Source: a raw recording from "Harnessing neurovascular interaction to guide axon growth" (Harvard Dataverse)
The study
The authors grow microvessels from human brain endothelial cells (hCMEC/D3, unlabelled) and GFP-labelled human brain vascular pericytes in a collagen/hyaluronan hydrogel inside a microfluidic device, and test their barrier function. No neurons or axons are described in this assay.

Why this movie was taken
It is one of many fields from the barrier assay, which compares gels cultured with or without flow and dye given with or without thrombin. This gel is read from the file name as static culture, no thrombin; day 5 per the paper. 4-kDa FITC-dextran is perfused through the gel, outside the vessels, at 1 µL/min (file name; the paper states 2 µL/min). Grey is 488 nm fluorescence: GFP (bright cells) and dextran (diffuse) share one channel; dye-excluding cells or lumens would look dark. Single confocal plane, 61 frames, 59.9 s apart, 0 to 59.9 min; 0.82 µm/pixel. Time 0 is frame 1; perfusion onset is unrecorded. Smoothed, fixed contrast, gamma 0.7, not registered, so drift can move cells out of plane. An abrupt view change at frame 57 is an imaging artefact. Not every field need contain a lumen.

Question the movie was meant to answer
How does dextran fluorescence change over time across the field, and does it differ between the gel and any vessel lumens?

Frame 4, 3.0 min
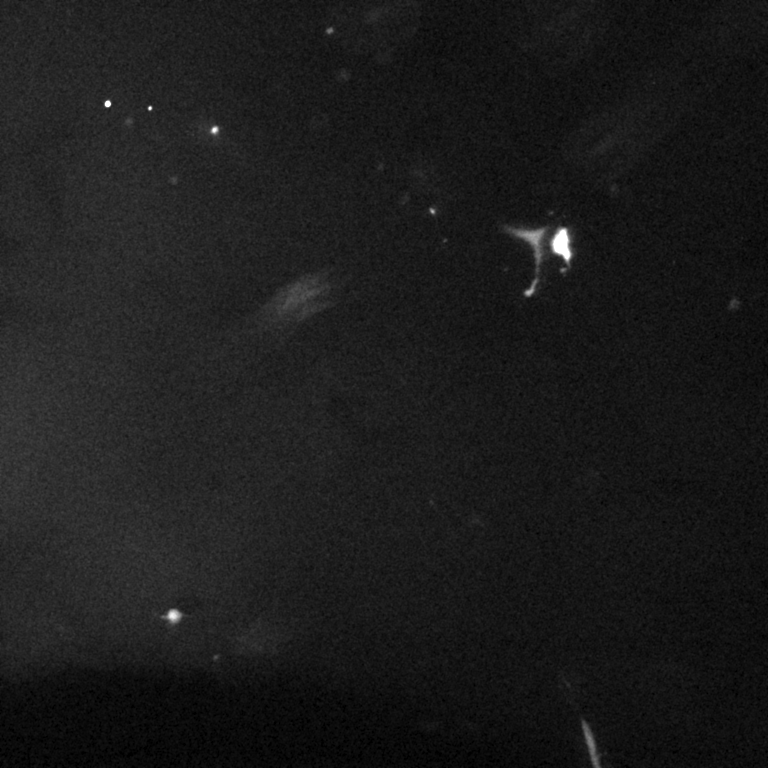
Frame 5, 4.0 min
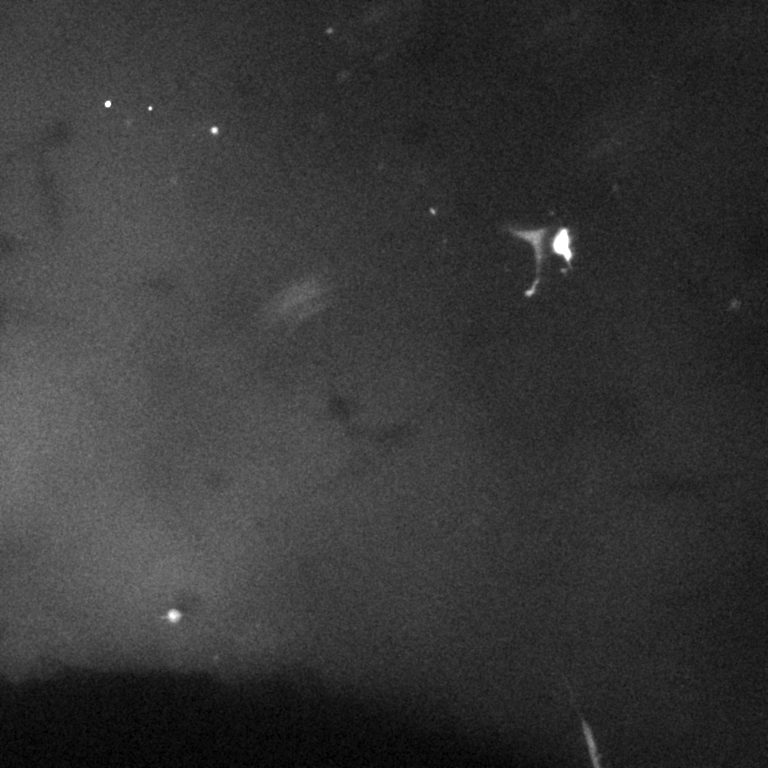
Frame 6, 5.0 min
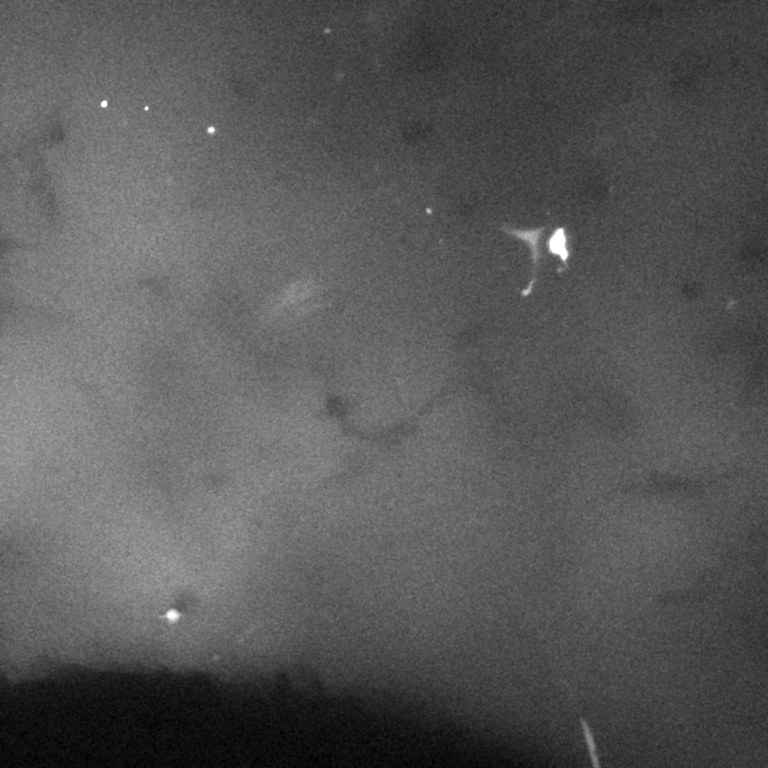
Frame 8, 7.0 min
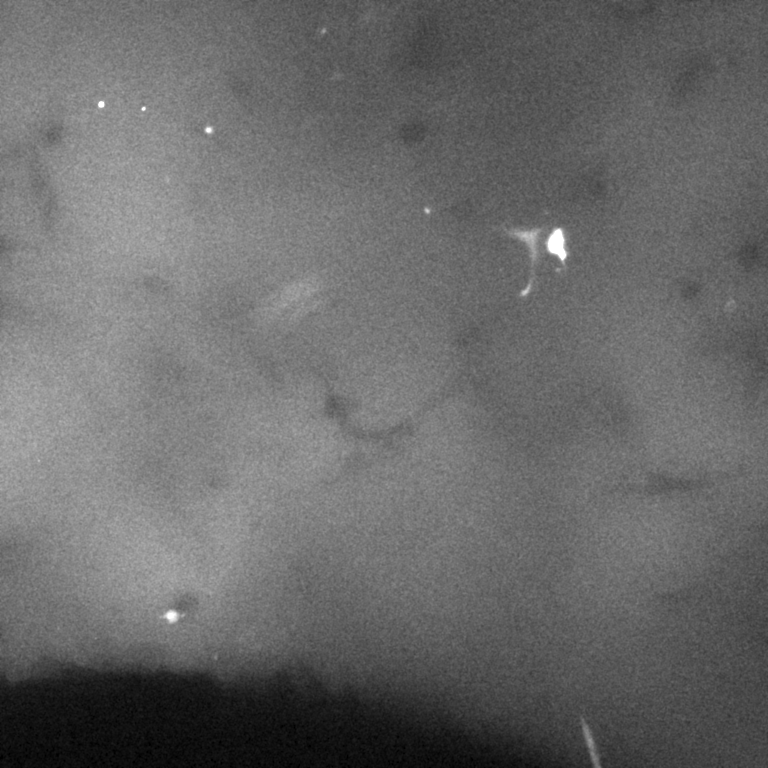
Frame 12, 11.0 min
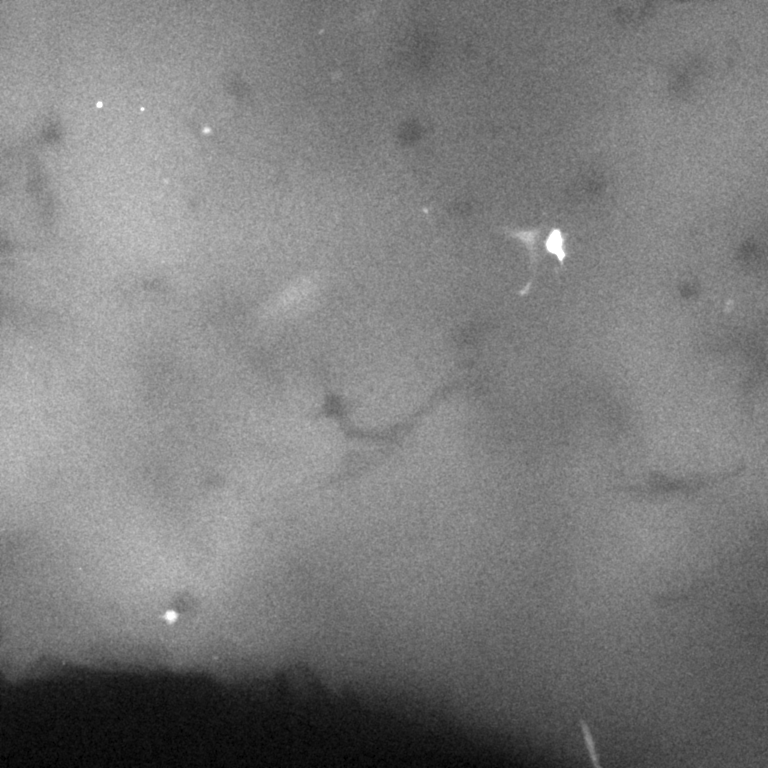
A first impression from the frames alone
The gel and its embedded cells are pushed away from the dye-rich side as dye arrives, then recoil over about 15 min. Seen in frames (notes): the branched pericyte and distant specks move together by about 8 µm by 3-4 min, sit about 5 µm off at 5 min and return to within 1-2 µm by 18 min, while cells near the dark region move under 2 µm. Rapid dye loading ends as recoil begins. Established: soft collagen/hyaluronan gels deform poroelastically under fluid load. Inference: a start-up pressure surge strained the gel, held more firmly near the dark region. Cells and junctions would then receive a mechanical pulse with the tracer, a hidden variable in a static-culture barrier assay. The background does not describe it.

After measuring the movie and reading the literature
Starting the dye flow briefly shoves the gel
As dye first enters a soft gel holding brain-vessel cells, 12 of 12 tracked objects away from the dark border shift about 8 micrometres and creep back over about 15 minutes, while 3 of 3 objects beside the border move less than 2 micrometres.

What cannot be tested comes first: no pressure or pump record exists, no dye-free flow was run, and no named device feature was tracked. The cause of the motion is therefore inferred.

The motion itself is clear. As dextran starts to enter this collagen/hyaluronan gel, 12 of 12 automatically tracked seeds away from the dark border move 9-11 px to the right by frame 4, and 3 of 3 near it move 1-2 px. A hand-chosen set peaks at 7.7 µm at frame 5, falls to 3.2 µm at frame 7 and about 0.3 µm by frame 18. Several dark, dye-excluding cells follow the same pattern; two elongated ones do not confirm it, perhaps because they lie along the motion.

A rigid shift or rotation fits field12 poorly (1.63 px left over, against 0.61 for a strained gel), though this rests on only three near-border objects. The shift follows the dye's direction of advance and begins while little dye is present.

The same-device field08 shows the same event, 11 of 11 tracks, at nearly uniform size. In n3 the gel is pushed from a bright dye region and returns past its start; its return is non-rigid over 7 tracks, but its push fits device motion. A high-hyaluronan gel moves about 40 px slowly, is close to rigid, and keeps moving while dye entry slows, which does not fit a short surge. The n2 gel, with steady dye entry, is still. One further field could not be tracked.

In field12 recoil starts during the fastest dye entry, so the first reader's link between end of loading and recoil is only approximate. A recoil constant near 5 min could reflect pore drainage, network viscosity or slowly falling pressure.

I hold that a start-up surge strained this gel, held near the border (about 75% for this field, about 50% across moving movies). The paper's passages read do not mention it. The nearest opened work, PMC5454344, gives the physics of flow-strained porous solids; collagen relaxation is also known. What is left as new is the measurement in a tracer assay, where fixed regions over a 12-13 µm lumen could slip. Effects on cells, junctions or permeability are untested. A pressure log, beads, a dye-free pulse and a slow ramp would decide it.

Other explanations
1) Whole-device drift or tug: about 8% for field12. Against: 3 of 3 near-border objects stay while 12 of 12 others move; for: field08 is nearly uniform, n3's push fits translation plus rotation as well as affine (0.67 vs 0.63 px) and high-HA field11 nearly so (3.19 vs 2.69). For those movies it remains open. 2) Rotation about the border in field12: about 3%; the rigid fit leaves 1.63 px against 0.61 px affine, and y-motion is about 0. 3) Gel slipping or bending as a sheet, without pore-fluid effects, under the same surge: about 8%; not distinguishable from poroelastic strain in one plane. 4) Focus change or tilt: about 3%; sharp GFP objects and dark cells shift together, though slow focus loss exists later. 5) Osmotic effect of dextran: about 2%; motion rises before most dye arrives and reverses while dye rises. 6) Cell contraction: about 1%; cells and specks move together within one frame. Priming by hand versus pump start is a different source of the same surge and cannot be told apart.

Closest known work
Nearest opened: PMC5454344 (opened in part), theory of flow-driven deformation of soft porous cylinders. Same: fluid injection strains a soft porous solid. Different: steady state, no cells, no tracer assay. PMC6868165 (opened in part): confined compression of collagen gels, biphasic model, relaxation after load; same material class, but load by a piston. PMC10539030 (opened in part): controls interstitial pressure and discusses solid stress on cells; the passages read report no start-up displacement. PMC6958526 (abstract only): poroelastic indentation. LEFT AS NEW: only the measured shift and return in a tracer barrier assay, with its size and time. Ten title-and-abstract searches at most were possible, so absence from print is weak.

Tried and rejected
First peak tracker jumped between neighbouring specks. Border-edge tracking was too blunt: the border is mostly parallel to the motion and dye blurs it. A two-exponential fit gave no stable fast component. High-HA field16 tracks were lost around its view change. Rigid-motion tests were run after the first submission: they support field12 and n3 recoil, and do not support field08, n3 push or high-HA field11 as clear strain, so my earlier wording on 'internal gradients' in the last was too strong. Thrombin movies not opened (limit of five). PROJECTION AND EXCERPTING: single confocal plane, no projection or averaging; smoothing and downscaling apply to every frame and cannot make a shift that differs by position; sampling at about 60 s may miss the true peak; out-of-plane motion is invisible.

